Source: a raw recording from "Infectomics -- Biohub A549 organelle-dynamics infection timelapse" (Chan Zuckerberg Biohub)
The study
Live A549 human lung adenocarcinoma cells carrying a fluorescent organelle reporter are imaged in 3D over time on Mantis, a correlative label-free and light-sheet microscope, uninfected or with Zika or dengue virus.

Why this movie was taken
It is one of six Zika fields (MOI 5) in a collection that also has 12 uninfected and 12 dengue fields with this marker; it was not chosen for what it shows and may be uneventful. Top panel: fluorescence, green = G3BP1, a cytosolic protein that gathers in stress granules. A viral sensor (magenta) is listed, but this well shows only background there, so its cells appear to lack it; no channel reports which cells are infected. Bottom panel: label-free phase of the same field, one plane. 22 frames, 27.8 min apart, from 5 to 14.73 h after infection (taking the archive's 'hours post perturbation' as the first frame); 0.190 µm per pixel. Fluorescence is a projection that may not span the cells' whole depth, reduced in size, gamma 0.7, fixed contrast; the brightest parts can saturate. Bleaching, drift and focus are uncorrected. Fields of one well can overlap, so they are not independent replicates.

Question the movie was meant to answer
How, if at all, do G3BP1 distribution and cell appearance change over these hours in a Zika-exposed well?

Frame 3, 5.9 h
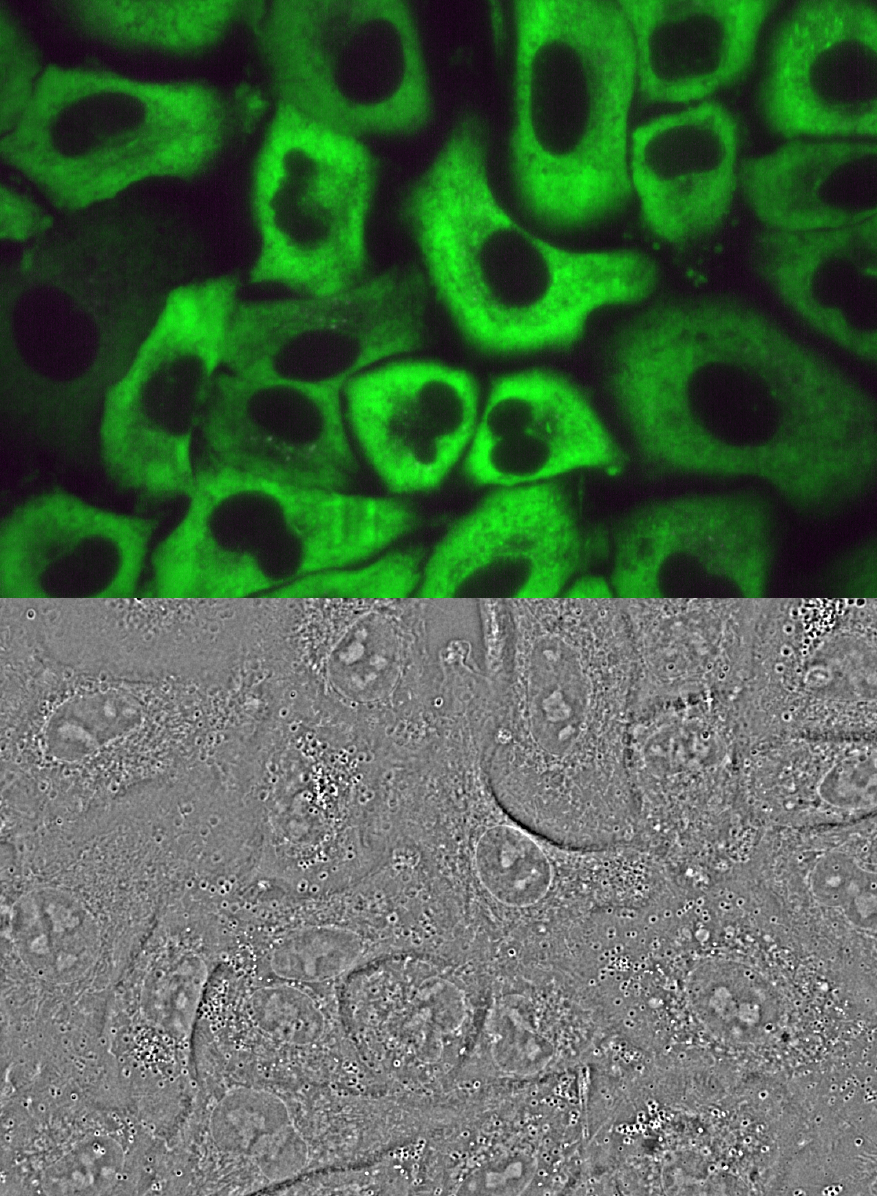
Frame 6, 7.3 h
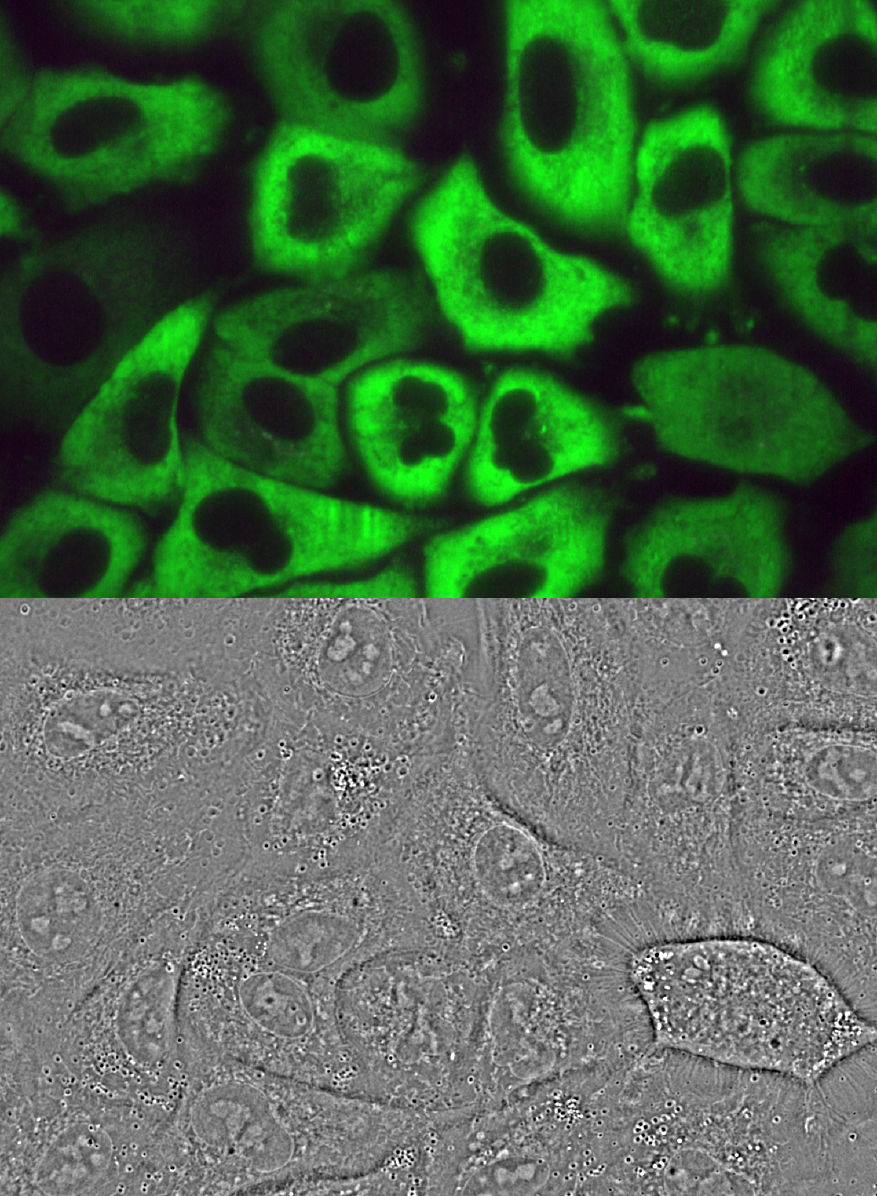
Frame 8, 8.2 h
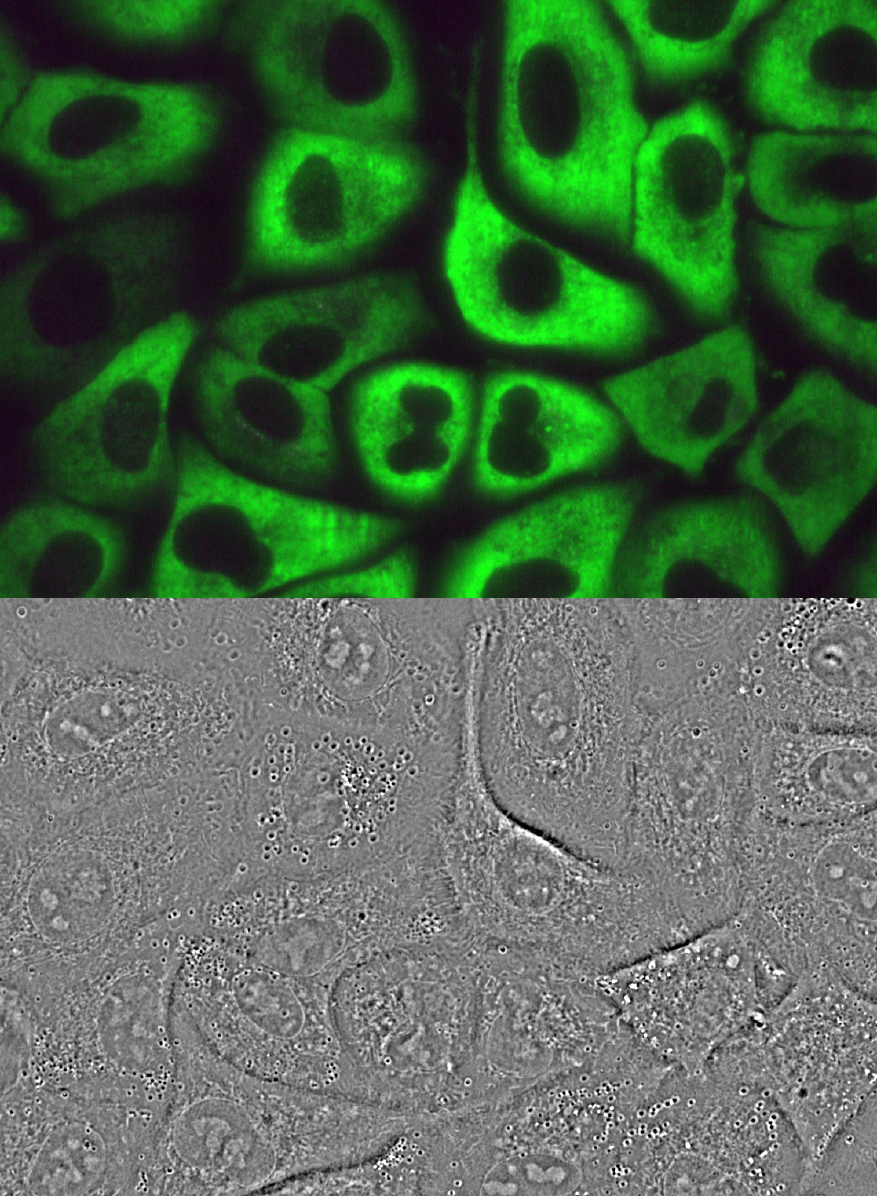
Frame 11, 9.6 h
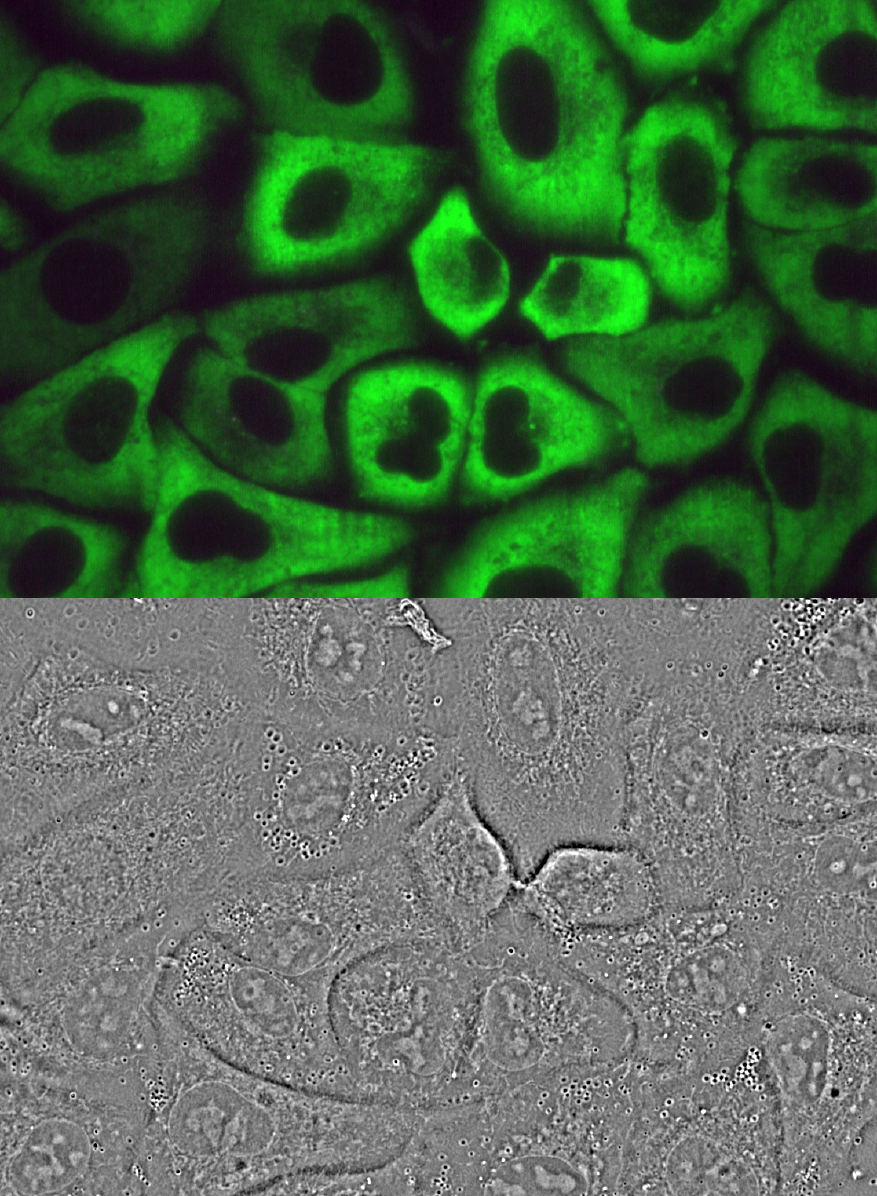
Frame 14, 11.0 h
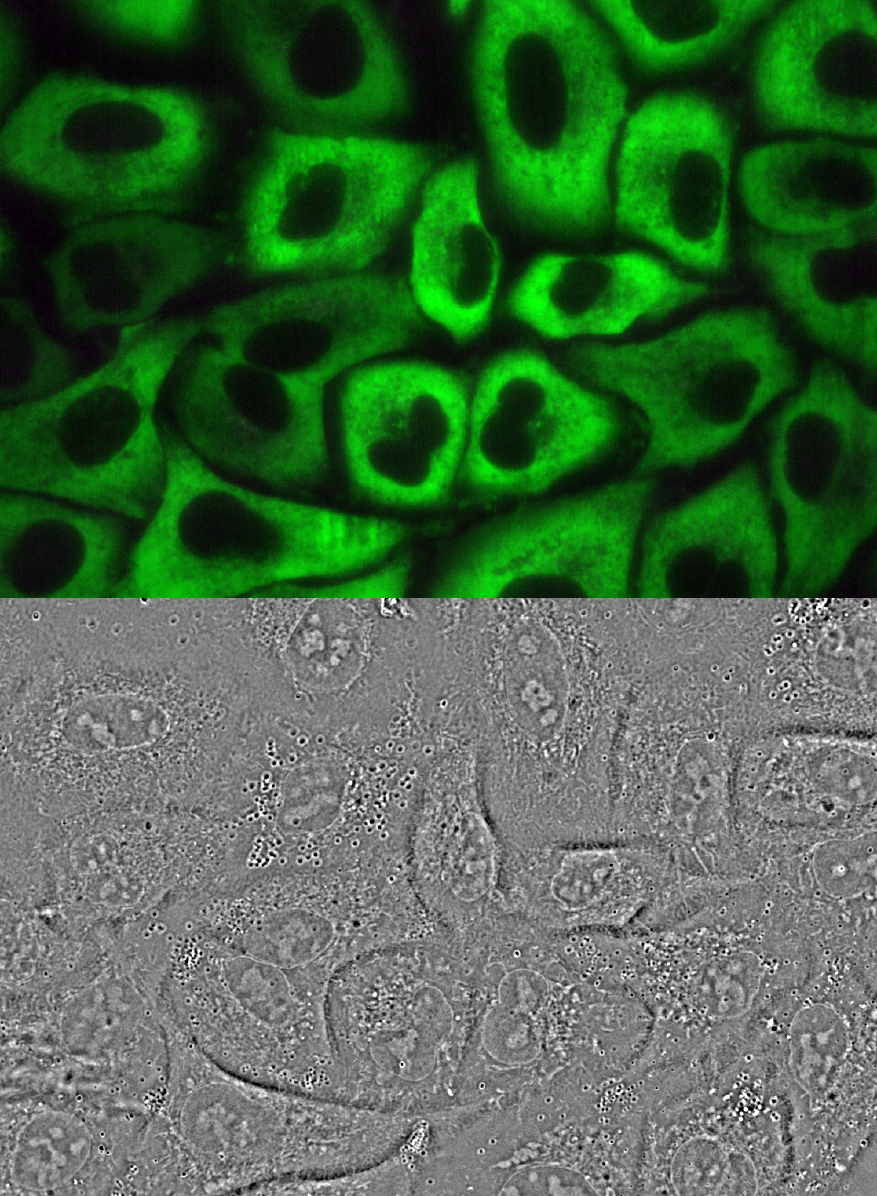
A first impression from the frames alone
Re-forming nuclei lie toward the sister, with the G3BP1-poor organelle patch on the far side. The notes record dim patches beside new nuclei but not their orientation. In the clearest pair, the arched cell's daughters, both nuclei hug the side facing the bridge and both dim patches lie on the opposite, poleward side, giving a mirror-symmetric layout. The lower early daughter, the left angular daughter and the right daughter of the last division look consistent with this. From established knowledge, centrosomes and Golgi fragments start near the former spindle poles, and membrane-dense regions exclude cytosolic protein. The patch is therefore probably the pole-derived centrosome/Golgi/ER cluster, and cytosolic G3BP1 may serve as a negative stain for post-mitotic polarity. The patch fades as the cell spreads, which could time the organelles' redistribution.

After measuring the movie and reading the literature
New nuclei near sister, dim zone far side
Soon after division the new nucleus sat closer to the sister side in 22 of 24 measurable daughter cells, and in 22 of 26 the cytoplasm beyond it was poorer in G3BP1 than the cytoplasm at its flanks, in uninfected as well as virus-exposed wells; what fills that dim zone was not tested.

Two tests limit this finding. The comparison that "far side" most needs, poleward against sister-facing cytoplasm, was possible in only 12 daughters and split 6 to 6. The identity of the dim zone cannot be tested, because the record has no organelle marker and I had a projection rather than the 3D stack.

What is seen is as follows. When an animal cell divides, each chromosome set rebuilds a nucleus between the cleavage site and the old spindle pole. In four divisions of this movie viewed closely, the nucleus hugs the sister side and an intermediate-grey, G3BP1-poor zone lies beyond it, most plainly in the arched cell's daughters. At least two other divisions in the movie were not examined. Across 13 hand-picked divisions, there was more cytoplasm poleward in 22 of 24 measurable daughters (10.1 against 2.2 um), and poleward cytoplasm was dimmer than lateral cytoplasm at equal distance in 22 of 26, in both daughters of 10 of 13 divisions.

Evidence against is real. The darkest sector pointed toward the sister in 9 of 26 daughters, against 15 poleward (9.2 expected). One uninfected pair was opposite in both daughters, and the left arched daughter was opposite at frame 11 before agreeing at frame 12. A thin blurred rim or poor nuclear masks may explain these, but I did not test that.

The layout does not need Zika: it is visible in uninfected wells (6 of 8 daughters poleward dimmer than lateral) and in one dengue division. Strength was not compared between conditions.

The likely cause, by inference, is the former spindle-pole region with its centrosome, microtubules and membranes. Dim zones flank some metaphase and anaphase chromosomes, and in the arched pair phase shows granules outside the nuclear rim where the patch lies. Projection of a tilted or cup-shaped nucleus could mimic the patch, and in some daughters it merges with the nucleus. I put the pole-region account at about 75%.

Fading is weakly supported. The poleward shoulder shrank from 7.2 to 2.1 um in the right arched daughter and dropped late in the left, but stayed at 4.2 of 5.5 um in an earlier daughter; one lateral shoulder was often as wide, so the measure is not specific.

The source is a record without a paper. The nearest paper opened, a review, says that one of two Golgi elements in each new daughter re-forms near the centrosome (PMC5879097). What remains new is only that a cytosolic G3BP1 reporter may show such a layout in negative. This is ordinary cell division, and a caution that a dim zone beside a young nucleus is not by itself a sign of infection.

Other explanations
1. Projection of a tilted or cup-shaped nucleus or chromatin lobe, about 15%. Mirror-symmetric tilt of sisters could put a half-grey shadow on both pole sides. For: patch merges with nucleus in main f8 right, other9 f8 right, other6 f14-15. Against: phase granules outside the rim in the arched pair, but phase is one plane that may differ from the projection. The needed test, the 3D stack, is not available here.
2. Thickness or edge geometry, about 10%: a nucleus pressed to the sister side leaves only the far side for a patch. For: it biases angles. Against: lateral cytoplasm at equal distance is brighter in 22/26, although cell thickness was not measured.
3. Microtubule aster itself against membranes gathered by it: both lie inside the main explanation and cannot be separated.
4. Zika effect: not needed, since the layout occurs in uninfected wells (6/8 daughters poleward dimmer than lateral); strength was not compared.
5. Drift, bleaching, saturation: do not act along each division axis; cannot readily explain it.

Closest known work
Nearest opened: PMC5879097 (passages), a review whose figure legend says that in cytokinesis two Golgi elements re-form in each daughter, one near the midbody and one near the centrosome. Same: an organelle cluster by the centrosome in new daughters. Differs: Golgi markers, not a cytosolic protein as negative stain. Its midbody-side cluster could also contribute to the sister-side dimness in some daughters, which is untested. Left as new: only the G3BP1-poor view of this layout in A549 cells.
PMC8834581 (passages): review of Golgi-centrosome links and spindle-dependent Golgi inheritance; no nuclear offset in the passages read.
PMC6071775 (passages): EM of telophase HeLa, at least 14,000 vesicles in one daughter; supports membrane-rich cytoplasm, not a polar patch.
PMC12669695 (not opened, abstract opening): without Aurora A activity, chromosome sets bend around NuMA-rich poles.
PMC9671068, PMC10690056 (not opened): ER around spindle poles in fly embryos.
PMC6613768 (not opened): Zika and stress granules. No hit of that search described this layout.

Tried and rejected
First segmentation: masks merged with neighbours and dark gaps; discarded as unreliable. It gave darkest direction within 45 degrees of poleward in 15/26, poleward dimmer than lateral in 22/26 and than sister side in 13/22.
Second: sister-side test inconclusive, 6/12. Third: darkest sector 15/26, with 9/26 toward the sister; poleward/lateral ratio below 1 in 22/26 (above 1 in arched left f11, one other2 f9 daughter, both other7 f6). Its time series crashed after f12 and was replaced by radial profiles, which were not patch-specific.
Not run or not possible: interphase control with the same measure, blinded selection, the remaining visible divisions, 3D stack, organelle markers, comparison of strength between conditions.

